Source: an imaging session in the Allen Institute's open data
# Visual cortex on an eight-second cycle: layer 2/3 in a mouse that sprints and stops

This mouse had nothing to do but watch pictures, and she spent the session running intervals. She sprinted for about five seconds, stopped dead for two or three, and set off again, 459 times in 75 minutes. Her primary visual cortex changed with every cycle. During a sprint its excitatory cells answered pictures twice as strongly, and a sawtooth of eye movements kept changing which cells answered. At each stop the responses halved and a few other cells took over. One of these, the most active neuron in the field, fired almost only while she stood still.

Running is well known to strengthen visual responses in mice. It usually comes together with arousal, however, and the two are hard to separate. This animal's pauses were too short for her pupil to shrink much, so they show the circuit hundreds of times with the legs still and the animal apparently alert.

## The circuit and the experiment

Excitatory neurons in layer 2/3 of primary visual cortex receive visual input largely through layer 4 and pass the result to higher visual areas. Local inhibition keeps their firing sparse, and inputs from elsewhere in the brain tell them about movement and arousal.

The Allen Institute imaged 252 of these cells, 175 µm deep in a patch about 350 by 400 µm, in a head-fixed, 130-day-old female. The cells carried the calcium indicator GCaMP6f. Their activity appears either as a relative rise in fluorescence (ΔF/F) or as discrete calcium events, which probably reflect bursts more than single spikes.

The mouse had been trained to lick when a repeatedly flashed picture changed. On this day the spout was withdrawn. For an hour, eight natural pictures appeared for 250 ms every 750 ms, with 357 changes of picture and 203 omitted flashes. They were not her training pictures, but she had seen them in three earlier sessions. Five minutes of grey screen came before and after, followed by ten showings of a 30-second film. All measurements below come from this one session, and ranges after ratios are 95% confidence intervals.

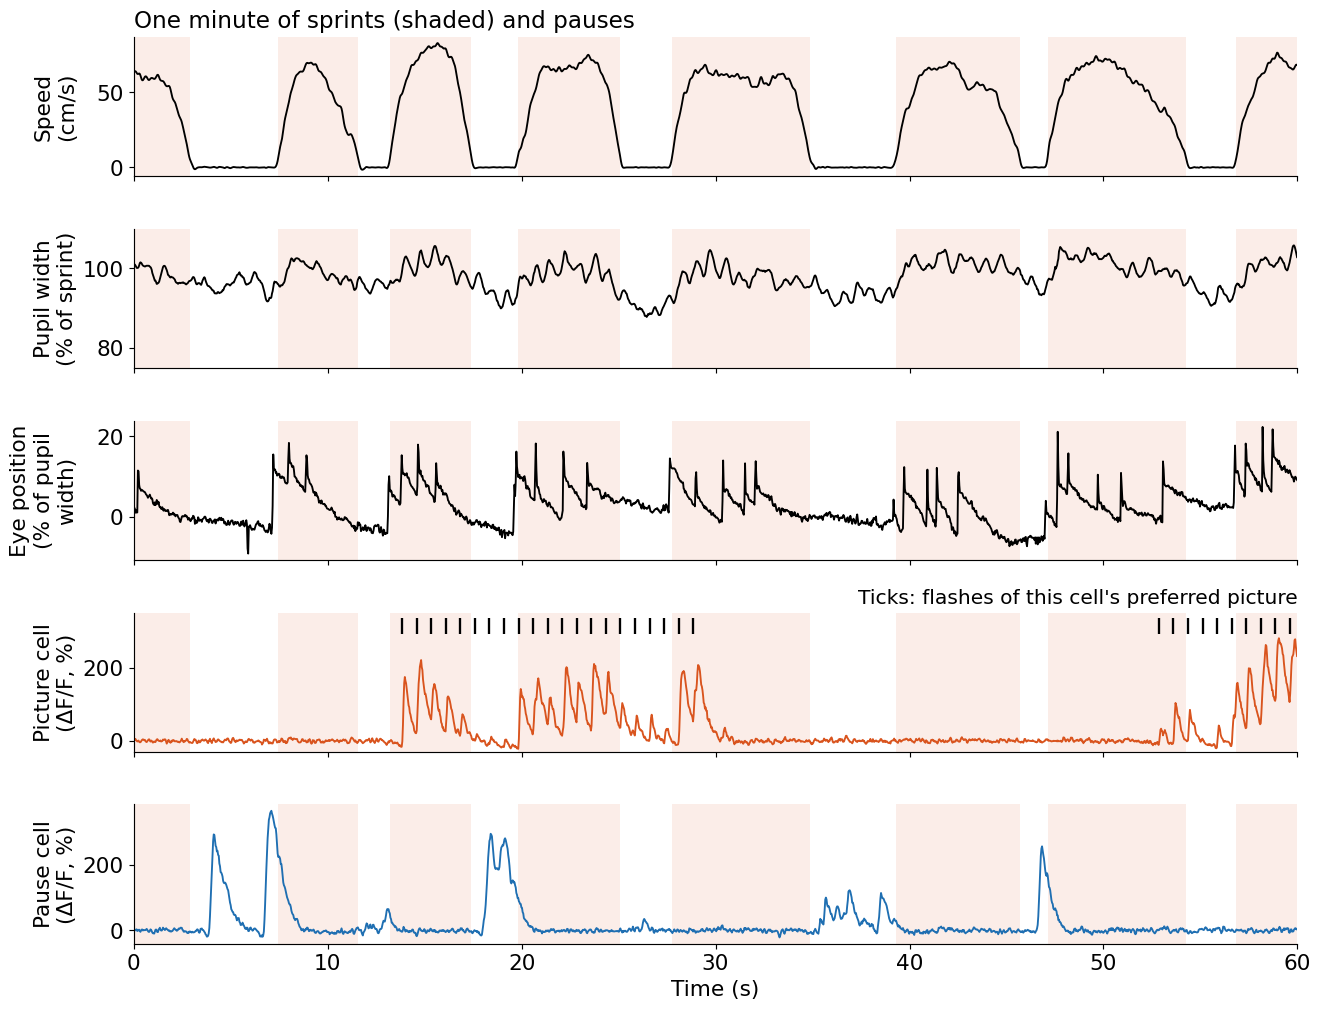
The figure shows one minute of the cycle, with two strongly active cells. The median sprint lasted 5.3 s and peaked at 78 cm/s, and the median pause lasted 2.5 s. The rhythm was the animal's own: it continued on the grey screen, and starts and stops were not locked to the flashes. Eight times she took a long rest of between half a minute and two minutes. For much of that time she fidgeted, with her eye narrowed or hidden, and may have been grooming. Her pupil kept 94% of its sprinting width in pauses but fell to 76% in rests.

## Running switches visual responses to double strength

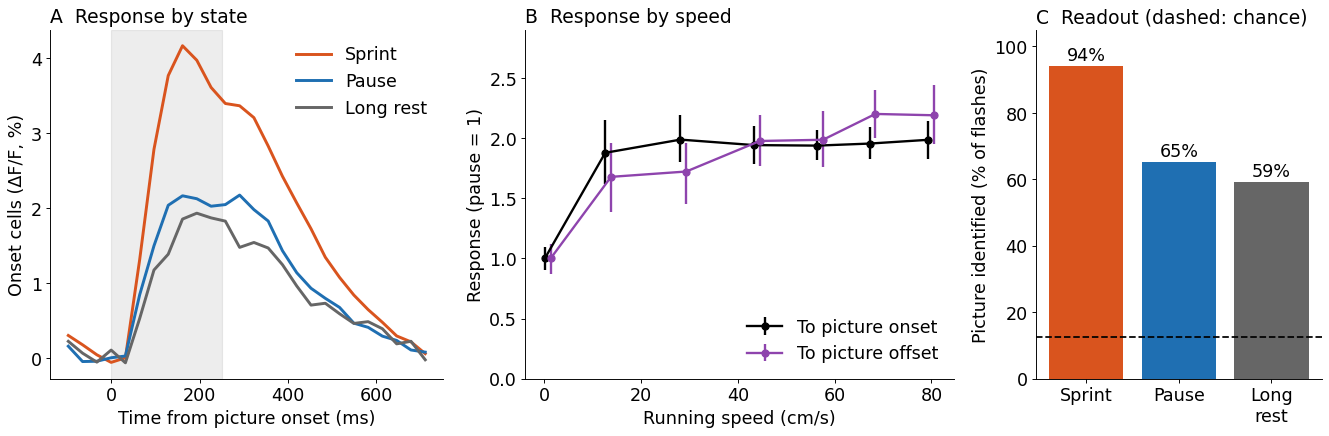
Cells that responded to the onset of a picture did so 1.96 times as strongly in sprints as in pauses (1.78–2.17). Panel A shows the time course, leaving out three exceptionally strong cells described later. Of 152 responsive pairings of a cell with a picture, 116 were stronger in sprints.

Speed hardly mattered to the onset response (panel B). It averaged 1.9 times its pause level at 5–20 cm/s, speeds she mostly passed through when starting or stopping, and 2.0 times above 73 cm/s. The boost ended promptly: within the first 0.6 s of a stop, responses were as weak as they were later in the pause. The difference mattered for what the population could convey. Its fluorescence response to a single flash identified the picture, in trials the readout had not been trained on, 94% of the time in sprints, 65% in pauses and 59% in rests, where chance is 12.5% (panel C).

Arousal, as far as the slow-moving pupil reports it, explains only part of this. The large constriction between pause and rest brought little further loss of onset response while the eye was visible (ratio 0.82, 0.61–1.09). At equal pupil size, sprints still raised responses 1.65-fold. The boost also held on flashes with no rapid eye movement nearby, at matched eye position, and across all 252 cells without selection. On the grey screen, sprinting did little for most of the population: activity was 0.9 to 1.2 times its pause level, depending on how many pause-preferring cells are left out. Running mainly amplified visual input.

The switch was not perfectly uniform. Below 35 cm/s, responses were 1.4 times as large during acceleration as during braking, although acceleration also brings more eye movements. Above 50 cm/s that difference vanished. And the responses that stood out most during stillness gained only 1.4-fold, against 2.5-fold for those that stood out in sprints, a gap that narrowed but did not close at matched eye position. Running therefore changed the mix of active cells as well as their strength, partly by way of the eye.

Other work offers a signal of the right shape. Cholinergic axons in visual cortex report whether a mouse is running better than how fast (Yogesh and Keller, 2024). In that study, though, stimulating those axons enhanced responses in layer 5 and not in layer 2/3. The familiar alternative, in which VIP interneurons release excitatory cells from inhibition by somatostatin interneurons, is also incomplete, because both types become more active during running with visual stimulation (Pakan et al., 2016). The probable cause is a fast movement-state signal acting at several stages, perhaps including the thalamus. This recording cannot locate it, or tell it from swings of arousal too quick for the pupil to follow.

## A few cells own the pauses

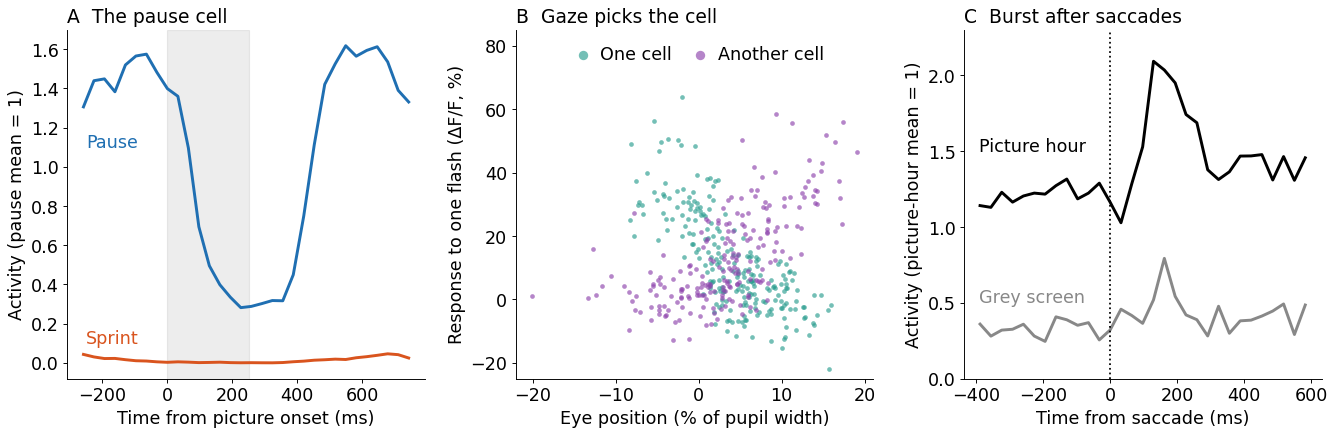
While 105 cells were reliably more active in sprints, 19 were more active in pauses. One of these was extreme. It produced 13% of all event activity in the field during the picture hour, and half of all activity during pauses. It fired in 85% of pauses, typically beginning 0.9 s after the stop, and fell silent as the next sprint began. Its activity was more than 200 times higher in pauses than in sprints.

Pictures suppressed this cell. Each flash cut its activity by 78%, and it recovered in the grey interval (panel A). It needed no pictures in order to fire, and kept a 66-fold preference for pauses on the blank screen. Eye position affected it, but at matched eye position the preference was still more than a hundredfold. Its large transients rose fast and decayed slowly, like ordinary calcium signals and unlike a cell shifting in and out of focus.

Nor did it simply follow a shrinking pupil: in long rests its activity fell to a third of the pause level. A different cell did the reverse, becoming 13 times more active in rests than in pauses. Pause and rest, which looked alike in the average onset response, were thus distinct states for individual neurons.

A plausible guess is that the pause cell receives steady excitation while the animal is alert, and is held down by inhibition that both pictures and running recruit. That would fit the known rise in interneuron activity during running. Whatever the cause, the field's summed activity is a poor guide to its typical cell. On the grey screen this one neuron was enough to make the whole population appear twice as active in pauses as in sprints.

## The eye helps decide which cells answer

The eye had its own part in the cycle. A rapid horizontal jump, or saccade, accompanied 91% of sprint starts but only 10% of stops. More followed during the sprint, about 0.7 per second, nearly all in the same direction, and after each the eye drifted back. The same picture therefore fell on a different part of the retina from flash to flash.

Within sprints, 115 of 225 onset and offset responses depended on eye position, beyond any effect of speed, pupil, elapsed time or sideways brain movement. The directions were balanced, with 59 favouring one side and 56 the other, and the dependences agreed between the two halves of the session (correlation 0.78). Panel B shows two of the clearest cases, each for its own preferred picture. Between the outer thirds of the eye's range, one cell's response fell from 28% ΔF/F to almost nothing, while the other's rose from 3% to 26%.

Among 26 cells with more than one gaze-dependent response, 14 preferred opposite eye positions for different responses. A general change in excitability would not do that. A small receptive field sliding on and off the features of a picture would, and this is the probable mechanism. Some of what looks like neural noise is thus likely to be accurate reporting of a shifted image. It is only some: gaze predicted a median 8% of flash-to-flash variance in the 20 strongest responses, reaching 55% at best, and essentially none in the typical weak response.

Saccades were also followed by a burst of activity, in 55 cells. Population activity rose about 1.5-fold, peaking 130–160 ms after the jump (panel C), and the burst was no smaller when the brain moved least. It was three times as large with a picture on the screen as between flashes, so much of it probably came from the image sweeping across the retina. On the grey screen it persisted at about a third of its size in the picture hour. These figures leave out the pause-preferring cells and one outlier that fired after 55% of grey-screen saccades. The pulvinar, a thalamic nucleus, is known to send visual cortex a non-visual saccade signal that begins before the eye moves (Miura and Scanziani, 2022). The burst here came only afterwards, and the screen's edges were still visible, so a purely visual origin remains possible.

## The end of a picture has its own code

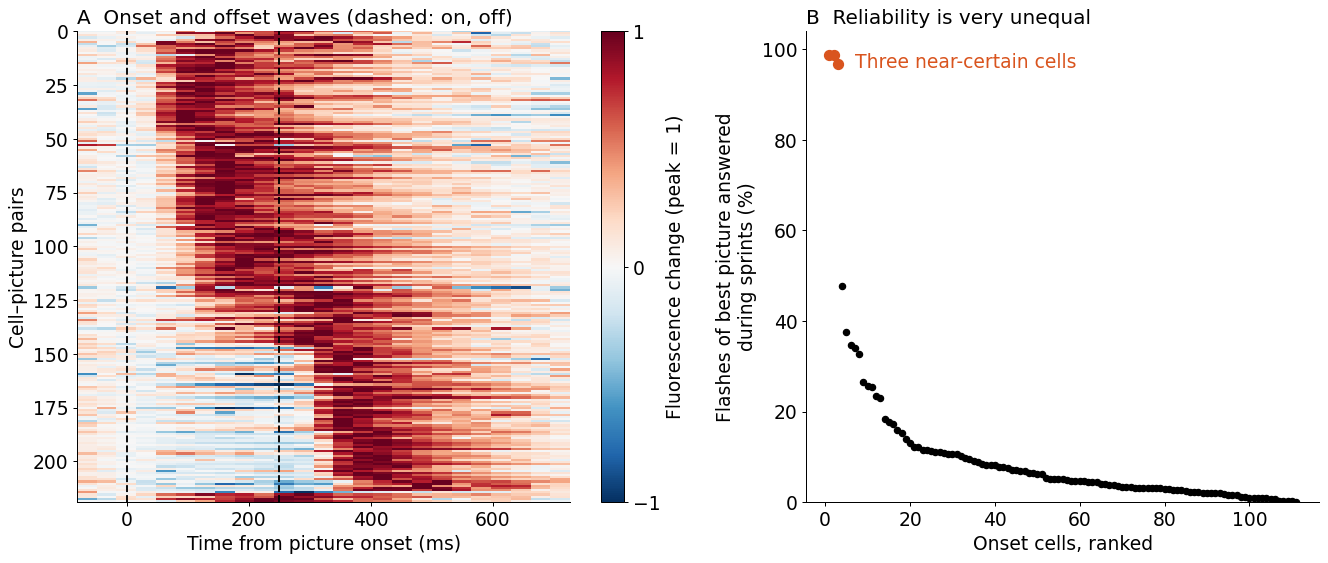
Each flash set off two waves of activity (panel A, where each row is one cell's response to one picture). Counting only cells that responded in both events and fluorescence, the first involved 111 cells, or 44%, and 81 of them responded to just one of the eight pictures. Responses reached half height a median of 94 ms after onset, with most between 59 and 146 ms. Their order was reproducible between separate sets of flashes (rank correlation 0.76).

The second wave followed the picture's disappearance and involved 44 cells, or 17%. It was quicker and tighter, reaching half height 70 ms after offset, with most between 52 and 93 ms. It was full-sized on the first flash of a new picture and absent when a flash was omitted, so it was a response to the stimulus and not a learned rhythm.

The second wave largely carried a new pattern. Even counting onset firing that merely outlasted the picture, only about one offset response in five came from a cell that also answered the onset of the same picture, twice the share expected by chance. Events in the offset wave identified the picture on 56% of flashes, against 69% for events at onset. A readout trained on onset events managed only 27% at offset. That is still above chance, probably because some onset cells kept firing.

The likely explanation is simple. When a picture gives way to grey, every bright patch darkens and every dark patch brightens, so the cortex briefly receives something like a photographic negative, which suits different cells. Rebound from inhibition may contribute. Offset responses also doubled in sprints, but they faded sooner. In the last second of braking they fell to 57% of their mid-sprint size, while onset responses kept 85%.

## Three cells are nearly certain and most are occasional

The median cell produced 1.2 detected events per minute. An average flash was accompanied by events in 4.4 of the 252 cells, compared with 1.5 when the flash was omitted. Event sizes were unequal too, with the largest tenth carrying 42% of the total.

Three cells stood apart (panel B). Each preferred a different picture and answered 97–99% of its flashes with an event during sprints, falling to 45–63% in pauses. The next best onset cell answered 48% in sprints and the median one 5%, while the three best offset cells reached about two thirds. The three near-certain cells supplied half of all onset-evoked event activity. Event detection favours large transients in bright cells like these: by plain fluorescence their share was 18%, the next best onset cell answered 66% of flashes and the median one 12%. They were also dispensable. Without them, picture identification from fluorescence over all states fell only from 82% to 77%.

Their prominence depended on the stimulus. During the film they ranked 11th, 26th and 166th in activity, and a cell's activity during pictures barely predicted its activity during the film (rank correlation 0.11). The film reliably drove 48% of the cells that had no clear picture response, and 41% of those that had one. In all, three quarters of the cells responded to one stimulus or the other.

Sparse responses to natural images are well established in this area (Yoshida and Ohki, 2020). The probable mechanism is a high firing threshold combined with narrow selectivity. With only eight pictures, a few cells happen to meet a near-perfect match, while many sit near threshold, where gaze and running can tip them into firing.

## Surprise matters less than sprinting

A change of picture raised onset responses by about 15% in fluorescence, or a third in events, relative to a well-repeated picture. The extra response was gone by the second flash. An omitted flash left population activity unchanged, and at most one cell reliably increased its firing, in line with earlier recordings of excitatory cells in this task (Garrett et al., 2020).

The flash after an omission was also enhanced, although it showed the same old picture. Responses rose by 18% in fluorescence, allowing for the calcium that lingers from one flash to the next, or 56% in events. An extra 750 ms of grey thus did about as much as a new picture. Recovery from short-lived adaptation, such as synaptic depression, could account for both effects without any prediction of what comes next. Neither matched the doubling the mouse produced by starting to run.

## Over the hour, background activity grows

From the first to the last quarter of the hour, onset responses during sprints fell by 22% in fluorescence, nearly all of it by the second quarter. The decline in events was smaller and uncertain, at 11%. Offset responses did not decline, and picture identification in sprints slipped only from 96% to 92%.

Background activity went the other way. Leaving aside the pause cell, the population was 2.1 times as active on the final grey screen as on the first, with 137 cells rising and 74 falling. The increase appeared in both sprints and pauses and lasted the full five minutes. It had been building during the pictures, when activity in the omission gaps grew by about half. Resting brightness changed by only about 2% in the median cell and noise by about 5%, which argues against a simple optical cause.

The pupil was 13% wider by the final grey screen, so slowly rising arousal is a reasonable guess. An after-effect of prolonged stimulation or of imaging itself, or a slow drift in focus, cannot be excluded. The circuit does not seem simply to have tired: its onset responses weakened while its background firing increased.

## What this session suggests

In this patch of cortex, the picture determined which cells could respond, eye position favoured some of them over others, and running set how strongly they answered. The last two changed every few seconds on a schedule the mouse set herself. A brief stop, with the pupil still wide, was enough to remove the benefit of running and to release a small set of otherwise quiet neurons. One field in one unusually energetic animal cannot show how common such pause cells are, and the inhibitory and modulatory inputs proposed to control them were not recorded.

